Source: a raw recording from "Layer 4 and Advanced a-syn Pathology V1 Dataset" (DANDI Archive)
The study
Alpha-synuclein preformed fibrils, which seed Lewy-like aggregates, were injected into mouse primary visual cortex (V1), and neuronal calcium was imaged there in vivo: in layer 4 at 3-6 months, and in Thy1-jRGECO1a mice at 11-13 months.

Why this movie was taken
It is one of many runs collected to follow V1 activity at a late stage. Live Thy1-jRGECO1a mouse 1159, 13 months after injection; the file does not say whether it got fibrils or was a control. The run is labelled DG, read as drifting gratings; stimulus times are not stored. Two-photon imaging of jRGECO1a, a red calcium indicator in excitatory neurons that brightens when they fire and does not label aggregates. Left: fluorescence, fixed contrast. Right: same field, dF/F above each pixel's 30th percentile, 0% (black) to +18% (white); fine speckle is noise, embossed edges are tissue motion. Excerpt of raw frames 842-1441 of 1500 (10 Hz), 4 averaged per frame: 150 frames, 0.4 s apart, 0-59.6 s of clip time. Rigidly aligned and smoothed in time and space, so brief or faint events may be blunted; bleaching uncorrected. Scale not recorded; picture may be rotated or mirrored. The recording was not chosen for its content and may be uneventful.

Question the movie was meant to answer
Does fluorescence in this V1 field change during the visual stimulation run, and if so where, when and how strongly?

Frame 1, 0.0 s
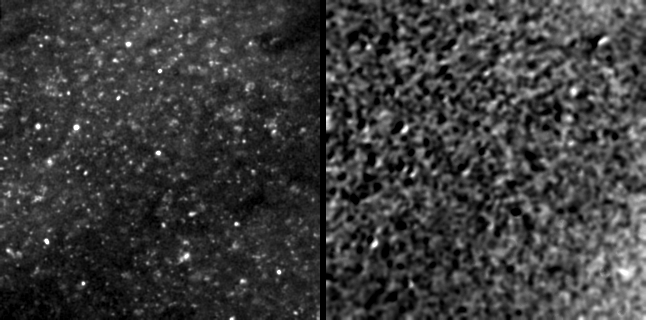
The tissue is mouse V1 thirteen months after injection, where Thy1-driven jRGECO1a reports calcium in excitatory neurons. When such a neuron fires, voltage-gated channels admit calcium, the indicator binds it and brightens, then fades as pumps clear the ion, with a half-decay of only about 0.1-0.2 s in V1 cells of Thy1-jRGECO1a lines [PMC6181368]. In healthy V1, drifting gratings drive subsets of neurons tuned to orientation and direction, along with the surrounding neuropil of dendrites and axons. This run asks whether such responses can be seen here; fibril-seeded aggregates might alter them, but this animal's treatment is unknown and aggregates are unlabelled.

At the start, the tissue consists of dim, diffuse neuropil strewn with compact bright puncta, with few clearly outlined cell bodies. Many puncta look too small for somata; they are probably indicator trapped in lysosomes, known in these lines [PMC6181368], or lipofuscin in an old brain, though some could be processes in cross-section. Darker patches may be vessels or their shadows.

No neuronal population is clearly active. Most of the dF/F field is speckle, with a broad modest elevation toward one edge, strongest around a compact spot near a corner. A second compact spot, beside a faint ring-like profile elsewhere in the field, is also raised by roughly 15%. The broad elevation could be neuropil or local activity, but a slight tissue shift or bleaching could also raise it, so its time course must decide.

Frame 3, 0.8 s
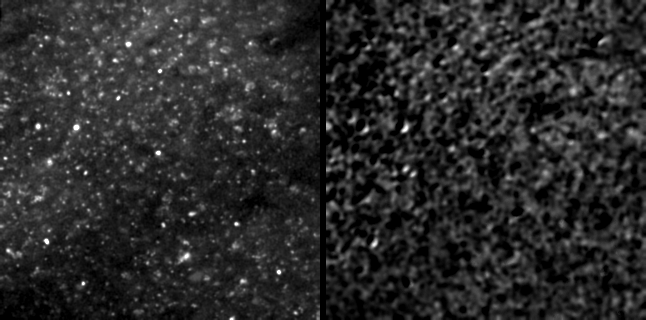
Neuropil calcium is probably falling back to baseline after an event that began before the clip. The broad elevation fades in two steps and is essentially gone by 0.8 s. It drops most where it was strongest, and the compact spot within it dims at 0.4 s and is then lost in the speckle. A decline over several hundred milliseconds suits calcium being pumped out of dendrites and axons and released by jRGECO1a after shared firing. The spot could be one active cell or process, but no soma outline confirms it.

Bleaching, which I raised earlier, now looks unlikely because this loss is too quick and regional. Paired bright-dark edges at several puncta persist as the haze fades, so sideways displacement explains it poorly; a small focal shift remains possible. The bright puncta hold steady, as expected of trapped indicator or lipofuscin. With no stimulus times, this decay cannot be tied to a grating's end.

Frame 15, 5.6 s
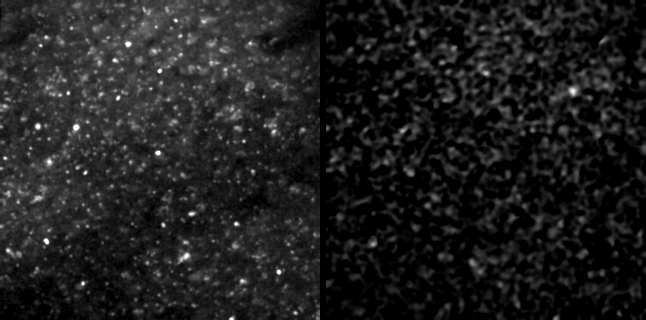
Local neuropil probably fires together again, and a separate small source stays active after it. Diffuse signal creeps up and, from about 3.2 s, builds to a peak at 4.0-4.4 s as a patch spreading in from one corner, where it gains about 6-7% against 1-2% in the centre. It is weaker at 4.8 s and gone by 5.6 s, a time course that suits shared calcium entry into dendrites and axons followed by clearance. The tissue also shifts slightly near the peak, sharpening paired edges at many puncta, so movement accompanies this rise. A shift that small would not by itself lift smooth neuropil at one corner, though a focal change is possible.

Well away from that patch, the compact spot beside the ring-like profile, bright at the start and fainter in between, stands out again by 4.0 s and persists to 5.6 s as its surroundings darken. Repeated firing in one neuron or dendrite could hold its calcium up, but no soma outline settles which.

By 5.6 s the whole field is dimmer and the paired edges have weakened. The tissue has probably shifted back, so this late drop need not be neuronal silencing.

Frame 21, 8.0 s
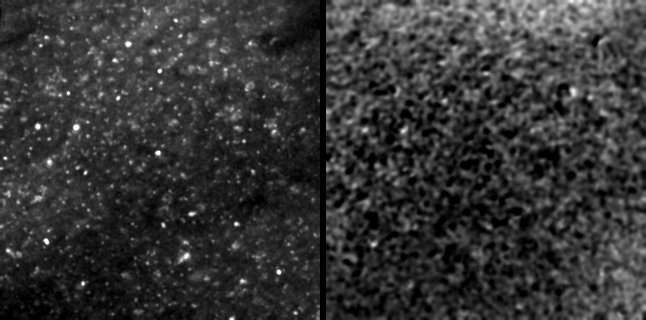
Neuropil calcium probably rises again across much of the field, this time more widely than around 4 s. The tissue stays near baseline until about 6.4 s, lifts slightly through 7.2 s, then brightens clearly at 7.6 s and most steeply at 8.0 s, by 6-7% along one edge and near a neighbouring corner but only about 2% in the centre. Such spread suits many dendrites and axons admitting calcium together, as in a shared cortical state change or a visual response; without stimulus times these cannot be separated.

Local motion accompanies this rise: by 8.0 s dark partners sharpen beside the compact spot and at the margin of the dark, vessel-like patch. The tissue as a whole hardly shifts, however, and puncta keep their contrast against the neuropil to within about 1%, so a focal change can account for only a small part.

The compact spot holds nearly steady throughout, next to a faint ring-like profile that may be a soma. Its persistence and new dark partner weaken my repeated-firing reading; a displaced bright structure is now at least as likely.

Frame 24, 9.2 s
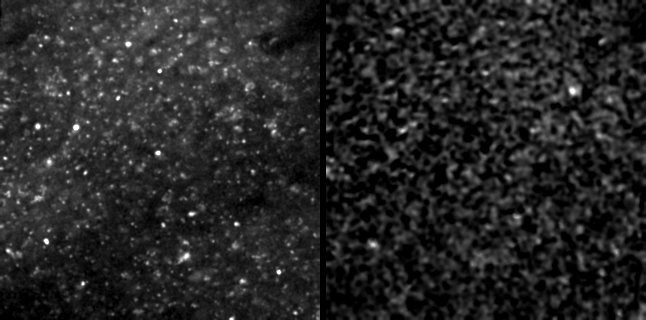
The widespread rise in neuropil calcium probably ends here. The tissue stays elevated through 8.4 s, with the brightest edge already easing while the neighbouring corner holds, then drops sharply by 8.8 s and lies near baseline at 9.2 s. Decay over less than a second suits calcium clearance and unbinding from jRGECO1a after shared firing. However, the dark partners at the compact spot and vessel-like margin fade over the same interval, so tissue displacement relaxes alongside the haze. Either a focal change produced part of both, or the mouse moved during a brain-state change that also drove the neuropil.

The compact spot outlasts both, staying bright at the margin of the faint ring-like profile after its dark partner disappears. That weakens the sideways-displacement reading I favoured at 8.0 s and makes sustained calcium in one neuron or process plausible again, though a slow focal drift could do the same. A second, weaker persistent spot coincides with a bright punctum, where slight motion is the likelier cause.

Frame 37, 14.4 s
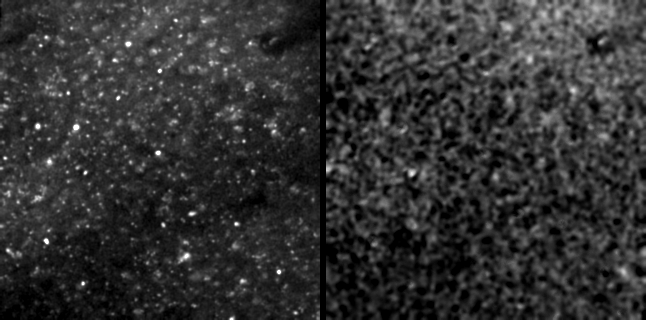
Neuropil probably fires together twice here, first locally, then across most of the field. From 12.0 s calcium signal rises in a patch at one corner, peaks at about 12.4 s and is gone by 13.2 s, too brief and confined for bleaching. This is the same corner that led the rises peaking near 4.4 and 8.2 s, with nearly the same size, so the three lie about 4 s apart and a repeating visual drive becomes a real possibility. The field then dims to 13.6 s before brightening broadly at 14.4 s, most strongly along the edge and corner near the dark, vessel-like patch. That rise comes too early and in the wrong place for the next beat, so shared firing after a quiet spell, as in a cortical down-to-up transition, is a fair guess.

The vessel-like patch stays dark amid the rise, as expected if the signal comes from neuropil, but its edges and one punctum gain dark partners, so some tissue moved as well.

The compact spot stays bright to 12.0 s, weakens by 13.6 s, and barely exceeds its brightened surroundings at 14.4 s. Such persistence suits sustained firing or slow focal drift better than a single transient.

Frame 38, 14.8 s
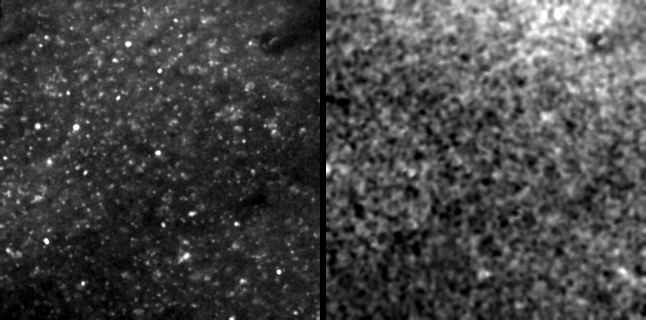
Neuropil calcium is probably still climbing as the widespread event that began around 14.4 s strengthens. The rise is steepest along the same edge and near the vessel-like patch, reaching about 10% there, and it weakens across the field toward the opposite corner, where tissue gains far less. Continued shared firing would admit calcium into dendrites and axons faster than pumps clear it.

The dark partners at the vessel-like patch and at one punctum soften while the haze grows. At 9.2 s the two relaxed together; their separation here favours calcium over sideways displacement. The puncta also keep nearly the same contrast against the neuropil, which makes a focal change an unlikely cause.

The compact spot beside the ring-like profile now almost merges with its brightened surroundings. Other small sources stand out. One lies over a cluster of puncta; another is the compact spot near the corner that faded at the start of the clip, now an elongated spot roughly 14% above its surroundings and without a dark partner. These may be locally active cells or processes, and the corner one has now lit up more than once.

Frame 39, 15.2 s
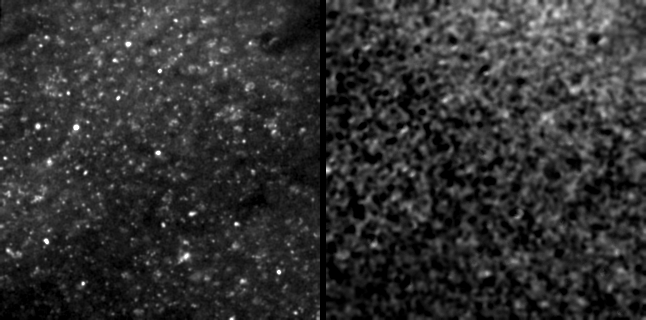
Neuropil calcium probably passes its peak and begins to fall, ending the climb seen at 14.8 s. The signal drops across most of the field within 0.4 s, including along the edge that had been brightest. That edge and the area around the vessel-like patch remain modestly elevated, while tissue farther away returns to near or below baseline. Clearance of calcium from dendrites and axons after shared firing slows would fit this partial decay.

Paired bright-dark edges return at several puncta and sharpen at the vessel-like patch while the haze falls. Lateral displacement and diffuse signal thus move in opposite directions, so sideways motion alone does not explain the haze, and the unchanged contrast of the puncta argues against a focal change.

The compact spot stands out again against the dimmer neuropil, bordering the dark-centred, possibly somatic ring. The source over the puncta cluster persists but weakens, so it was more than a single-frame flicker, and the one near the corner fades with its surroundings; renewed motion leaves their neuronal origin uncertain.

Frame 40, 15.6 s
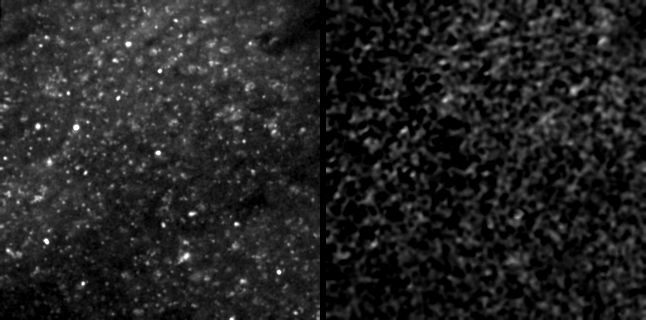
Neuropil calcium probably completes its return toward baseline, ending the widespread event that began around 14.4 s. The edge and the area near the vessel-like patch, still modestly raised at 15.2 s, lose most of their signal within 0.4 s, leaving only a faint excess on that side of the field. A full decline about 0.8 s after the brightest point suits calcium clearance from dendrites and axons plus indicator unbinding, and resembles the fall near 9 s. Bleaching would not reverse like this, and a focal excursion should have changed the contrast of the puncta, which held steady. The event peaked about 2.5 s after the rise at 12.4 s and led from a different margin, so it was probably spontaneous rather than another beat of the 4 s series.

The compact spot beside the ring-like profile stays bright as the haze disappears, so it does not simply follow the neuropil; sustained calcium in one cell or process, or slow focal drift, both remain possible. The source over the puncta cluster fades to a weak streak, roughly with its surroundings, which weakens the case for an independently active cell. A bright-dark pair persists at the vessel-like margin, so some displacement outlasts the haze.

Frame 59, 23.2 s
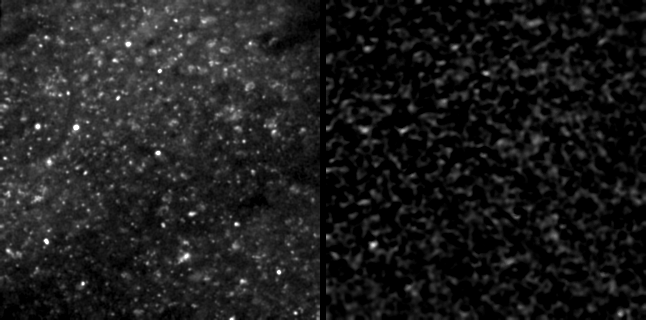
Neuropil in this V1 field probably has two more brief shared events before it quietens. The signal lifts over much of the tissue at 16.0-16.8 s and is largely gone by 17.6 s; it lifts again from 19.6 s, peaks at 20.0 s and is gone by 21.2 s. Both rises gain about 6% at the same corner and about 2% in the centre. Calcium entry into many dendrites and axons followed by clearance fits, and with the rises near 4.3, 8.2 and 12.3 s these complete five beats close to 4 s apart, which points to a repeating drive. Paired edges at puncta sharpen at 16.8 s, so some movement accompanies the first.

The compact spot beside the ring-like profile is still bright at 16.8 s, loses about a third of its excess by 17.6 s and is then hard to see against the speckle, although a weaker excess lingers and halves again by 23.2 s. A step followed by slow decline fits a focal change or drift at least as well as a cell that stops firing.

From 21.2 to 23.2 s the neuropil stays low, with no clear somatic transient. The spot remaining at 23.2 s overlies a bright punctum, so slight motion is likelier than firing.

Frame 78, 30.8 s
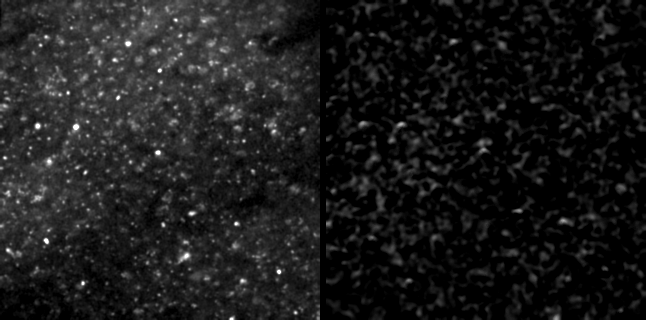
Neuropil near one corner probably fires together twice here, so the quiet after 21 s was only the gap between beats. Signal rises there to a peak at 24.0-24.4 s and is gone by 25.6 s, then returns at 28.0-28.4 s with a lift of 2-3% across much of the field, and is gone again by 29.2 s. Brief calcium entry into many dendrites and axons, followed by clearance, would fit, and the rapid reversals argue against bleaching.

These extend the series near 4, 8, 12, 16 and 20 s, so seven rises now follow one another about 4 s apart, led by the same corner; only the event at 14.4-15.2 s falls between beats. Regularity like this suits a repeating visual stimulus better than spontaneous cortical fluctuation, though stray display light would keep the same time.

Between 28.4 and 29.6 s the tissue jumps to a slightly different position and the puncta lose some contrast, so the low level reached at 29.6 s is partly mechanical. It recovers only slightly by 30.8 s. The small remaining sources sit mostly at puncta edges, so displacement explains them better than firing; no soma shows a clear transient.

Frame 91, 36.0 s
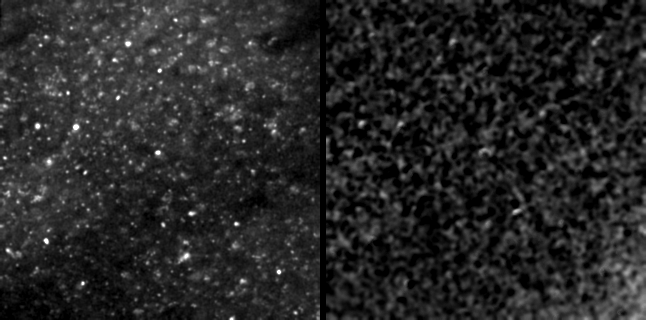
Neuropil calcium probably rises twice more, first weakly and locally, then across most of the field. Signal lifts near one corner by 31.6 s, narrows to its extreme edge at 32.4 s and is gone by 33.6 s. The tissue stays low through 34.4 s, recovers slightly at 35.2 s, then brightens broadly at 36.0 s, again most strongly at that corner. Such a fast, shared rise fits many dendrites and axons admitting calcium together.

With the rises near 24.4 and 28.4 s, these extend the roughly 4 s spacing, which makes repeated stimulation more plausible, though a slow cortical rhythm or periodic focal movement could match it. Uniform stray light now looks less likely, because the darkest, vessel-like patch does not brighten most.

The small steady sources overlie or edge bright puncta throughout, so displacement explains them better than firing. No soma shows a sustained transient.

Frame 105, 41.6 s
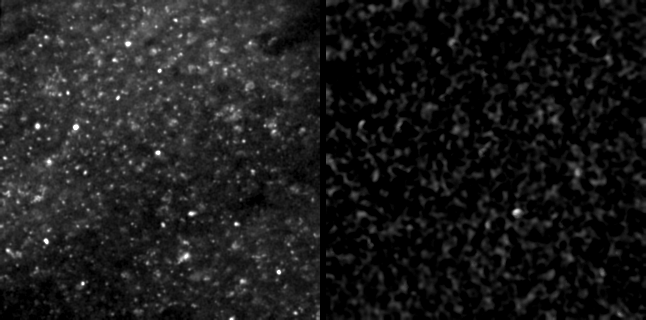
Neuropil in this V1 field probably completes one shared event and then has another. The broad signal peaks near 36.4 s, still lingers at 36.8 s, now also along the edge opposite the earlier corner, and is gone by 38.0 s. Tissue stays low through 39.2 s, lifts again to a peak at 40.4 s, strongest at the edge and the corner, and returns to near its lowest level at 41.6 s. Calcium entry into dendrites and axons, cleared within about a second, fits both.

Both fall on the 4 s series, supporting a repeating drive. The excess sits at opposite margins, about 3-7% against 2% in the centre, which could suggest stray light or focal change. However, puncta hold their contrast as the haze peaks, and in another grating run from this mouse the same 4 s rhythm nearly vanishes over a large vessel, so a signal from the tissue is likelier than light added evenly to the image.

Puncta edges sharpen at 36.8 s and persist at 38.0 s without the haze, so displacement and haze separate again. One source over a bright punctum stays on throughout and becomes rounder; a small focal shift is likelier than firing. No soma shows a clear transient.

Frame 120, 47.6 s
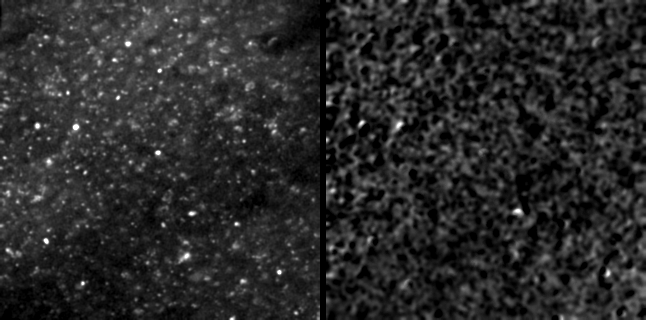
Neuropil in this V1 field probably goes through two more shared calcium rises, a weak one and then a stronger one just as the interval ends. The tissue lifts faintly by 42.4 s and stays slightly raised at 43.6 s, when the excess gathers at one corner. It fades through 44.8 s to its lowest level of the interval at 45.6 s, then brightens broadly between 46.4 and 47.6 s. The corner rise, at 44.0 s, and the last one fall on the 4 s series, supporting a repeating drive, but the lift at 42.4 s falls between beats.

The last rise includes the centre as well as the margins. Calcium entry into many dendrites and axons fits, but puncta edges brighten by 46.4 s, before the haze, and gain dark partners at 47.6 s. Movement thus starts first, and puncta briefly lose about 5% of their contrast near 46.8 s, so a focal change accompanies it; arousal could underlie both the movement and part of the calcium rise.

The persistent source over its punctum narrows beside a dark partner, favouring displacement over firing. No soma shows a clear transient.

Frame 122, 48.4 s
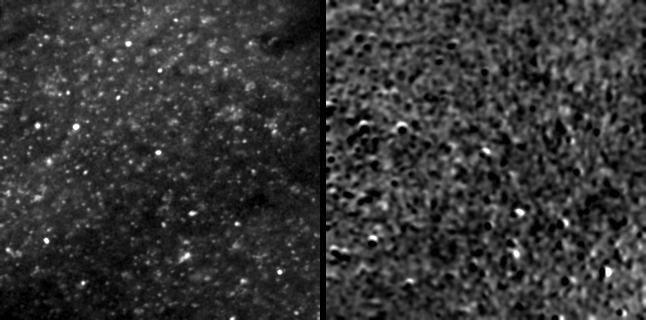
Neuropil calcium probably keeps climbing to a plateau, so the shared rise that I saw as just starting at 47.6 s was not yet at its peak. The diffuse signal lifts over most of the field by 48.0 s and largely holds at 48.4 s, about 4% above the preceding trough in the centre and 7% at the corner that led earlier beats, while the centre becomes patchier. Continued firing that admits calcium into many dendrites and axons faster than pumps clear it would fit. The peak falls on the 4 s series but is the broadest of those beats.

Movement is now strong, however. By 48.4 s many puncta across the field gain bright-dark pairs or dark partners together, including an elongated group of very bright puncta that had been unremarkable before. Separate neurons would hardly start firing in register with fixed puncta, so tissue displacement explains these new sources better. The haze rose mostly before this sharpening, so sideways motion does not account for it, but a focal change or arousal-linked movement could contribute. No soma shows a clear transient.

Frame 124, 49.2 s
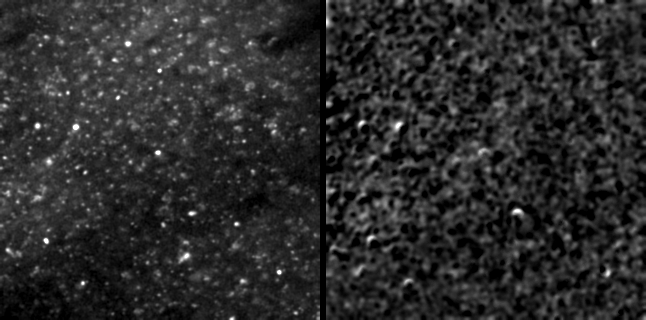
Neuropil calcium probably falls back as the shared event that began near 46.4 s ends. The diffuse signal eases across most of the field by 48.8 s, lingers in a patch near one corner, then drops more steeply to near baseline by 49.2 s. Clearance of calcium from dendrites and axons, with unbinding from jRGECO1a, fits this sub-second decay.

Displacement relaxes on nearly the same schedule. Bright-dark pairs weaken at some puncta by 48.8 s but stay sharp at others across the field, so the tissue probably deformed unevenly, which rigid alignment cannot correct. Most pairs have faded by 49.2 s. The source over the puncta cluster disappears with them, supporting the motion reading of 48.4 s. Because haze and pairs relax together, a focal change returning to its starting depth explains this fall about as well as calcium does.

The persistent source shrinks to a crescent along one edge of its punctum, again favouring displacement over firing. No soma shows a clear transient.

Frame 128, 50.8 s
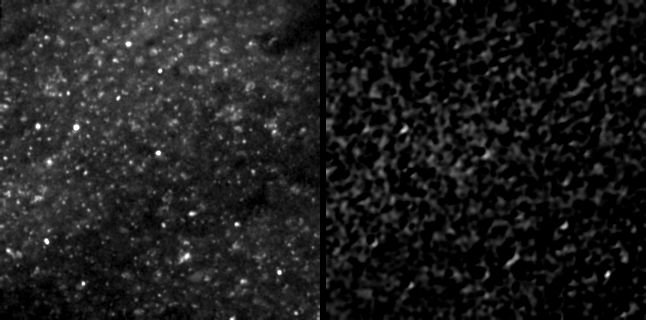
Neuropil calcium probably finishes draining away here, taking V1 back close to the level between beats. The diffuse signal barely changes through 49.6 s, slips at 50.0 s, then falls clearly by 50.4 s and further by 50.8 s, lasting longest in the centre while the margins darken most. I called 49.2 s near baseline; it was a modestly raised shelf before this second drop, and even 50.8 s is not as low as the troughs near 29.6, 34 and 45.6 s. Reduced firing, with calcium clearance outpacing entry into dendrites and axons, would fit.

The tissue also swings back past its resting position: bright edges at several puncta weaken by 49.6 s, then reappear on roughly the opposite sides by 50.0–50.4 s. The persistent source likewise moves around its punctum and is gone by 50.8 s, while the puncta cluster gains only an edge streak, strengthening the displacement reading for both. The swing precedes most of the darkening and the puncta lose contrast near 50 s, so an accompanying focal shift probably contributes. No soma shows a clear transient.

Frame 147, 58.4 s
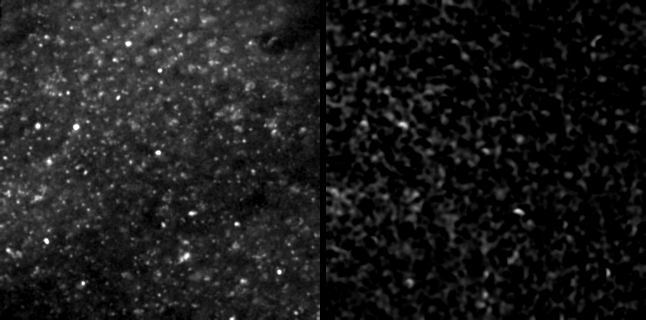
Neuropil in this V1 field fires together once more, probably, then falls to one of the lowest levels of the clip. The diffuse signal peaks at 52.0 s, most along the edge opposite the vessel-like patch and at the corner that led earlier beats, and is largely gone by 53.2 s. Brief calcium entry into dendrites and axons followed by clearance fits.

This is the thirteenth successive beat since 4.3 s, with an average spacing of 4.00 s and a scatter of only 0.1-0.2 s, regularity expected of a stimulus clock and unlike most spontaneous cortical rhythms. The next beat, due near 56 s, does not appear: the corner changes by less than 1% instead of the usual 4-7%. The stimulus probably paused or ended, or showed a blank, since a response this consistent would hardly fail by chance.

The slow decline to 56-57 s is deepest on the side with the vessel-like patch, so slight tilt or defocus may add to reduced firing; bleaching may contribute too. A slight recovery appears by 58.4 s, mainly on the opposite side. From 52.0 s several puncta keep crescents on similar edges, consistent with a lasting displacement. No soma shows a clear transient.

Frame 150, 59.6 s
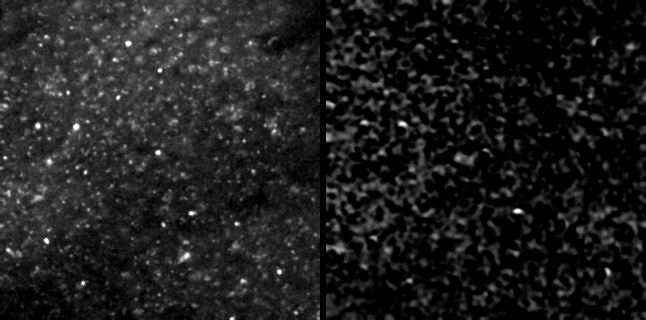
Neuropil calcium in this V1 field recovers only slightly as the clip ends, with no new shared event. The diffuse signal creeps up from its 56-57 s low, mainly on the side away from the vessel-like patch, where tissue stays near or below baseline. Part of the apparent gain at 59.6 s may be stronger speckle where temporal smoothing runs out of frames. A small central patch, faint at 59.2 s, stands out by 59.6 s; it could be a local process becoming active, but the clip ends before that can be tested. A beat due near 60 s also cannot be judged.

Crescents stay on similar edges of several puncta throughout, supporting the lasting displacement I inferred and arguing against firing there.

Over the clip, fluorescence changes mainly as brief, modest, diffuse rises. Thirteen of them keep strict 4 s time from 4.3 to 52 s, and the same period appears in other grating runs but not in a spontaneous run from this mouse, so visual drive is the likeliest cause. The largest event, at 14.4-15.2 s, falls off that beat. No soma shows a clear transient, and nothing here can be assigned to alpha-synuclein pathology.

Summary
In V1, firing excitatory neurons admit calcium, which brightens Thy1-driven jRGECO1a until pumps clear it. Here most change was in the diffuse neuropil of dendrites and axons, amid bright puncta that stayed steady apart from displacement. One rise was fading at 0.0 s. Thirteen more peaked near 4.3, 8.2, 12.3, 16.4, 20.0, 24.2, 28.2, 32.1, 36.4, 40.4, 44.1, 48.3 and 52.1 s, almost exactly 4 s apart. Most faded within about a second, as expected of brief shared calcium entry and clearance. A larger, off-beat event came at 14.4-15.2 s, and the beat due near 56 s was missing. The tissue was lowest in raw brightness near 56-57 s and recovered slightly by 59.6 s. Movement was strongest from 46 to 51 s, when many puncta gained bright-dark pairs, and the tissue jumped slightly at about 29 s. Most beats and the 14.8 s event left puncta contrast nearly unchanged, so focal change does not explain them; near 48 s it may contribute. No soma showed a clear transient.

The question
Largely answered. Fluorescence changes during the run, as diffuse neuropil rises every 4.00 s (scatter 0.1-0.2 s), with 4-7% dF/F at one corner and usually 1-2% in the centre (about 4% near 48 s). The largest event, at 14.8 s, reached about 6% over the field and 10% along one edge. The same 4 s period appears in another grating run from this mouse and in grating runs from two other mice, but not in this mouse's spontaneous run at 11 months. In this mouse's two grating runs the peaks fall at nearly the same point of a 4 s cycle counted from the start of the run. Stimulus locking is therefore likely, though stimulus times are missing. Even stray display light is unlikely to be the source, because in the second run the rhythm is six to nine times weaker over a vessel than in tissue. In V1 layer 2/3, neuropil responds to gratings more reliably than single cells do [PMC5519560]. Orientation tuning, somatic responses and any effect of alpha-synuclein cannot be judged.

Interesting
1. The corner leads every beat with similar amplitude, then stops at 56 s, 140 s into the run. A retinotopically matched patch driven by each stimulus, ending when the stimulus set ended, would explain both; this is a guess. Confidence is high in the period, moderate in visual drive. Test with stimulus timestamps, blank-screen runs and retinotopic mapping.

2. The broad 14.4-15.2 s event is off-beat, led from a different edge and left puncta contrast unchanged. It was probably spontaneous or arousal-linked firing. Confidence is moderate. Test with pupil and running records.

3. No soma fired clearly here, although the same search found dozens of clear local transients in this mouse's 11-month spontaneous run and hundreds in a grating run from another mouse. A neuropil-rich depth, lost somata or weak expression could each explain this. One small elongated source at the responding corner did brighten with several rises (0.0, 4, 12, 14.8 and 28 s) without a dark partner, and may be a responsive process. Confidence is low. Test with z-stacks and matched fields over time.

4. A compact spot beside a ring-like profile was raised from 0.0 s, peaked near 9-12 s, dropped between 16.8 and 18 s and decayed to baseline by about 30 s. Sideways motion accounts for only part of it; slow focal drift or prolonged calcium elevation remain. Confidence is low. Test with volumetric imaging and a calcium-independent marker.

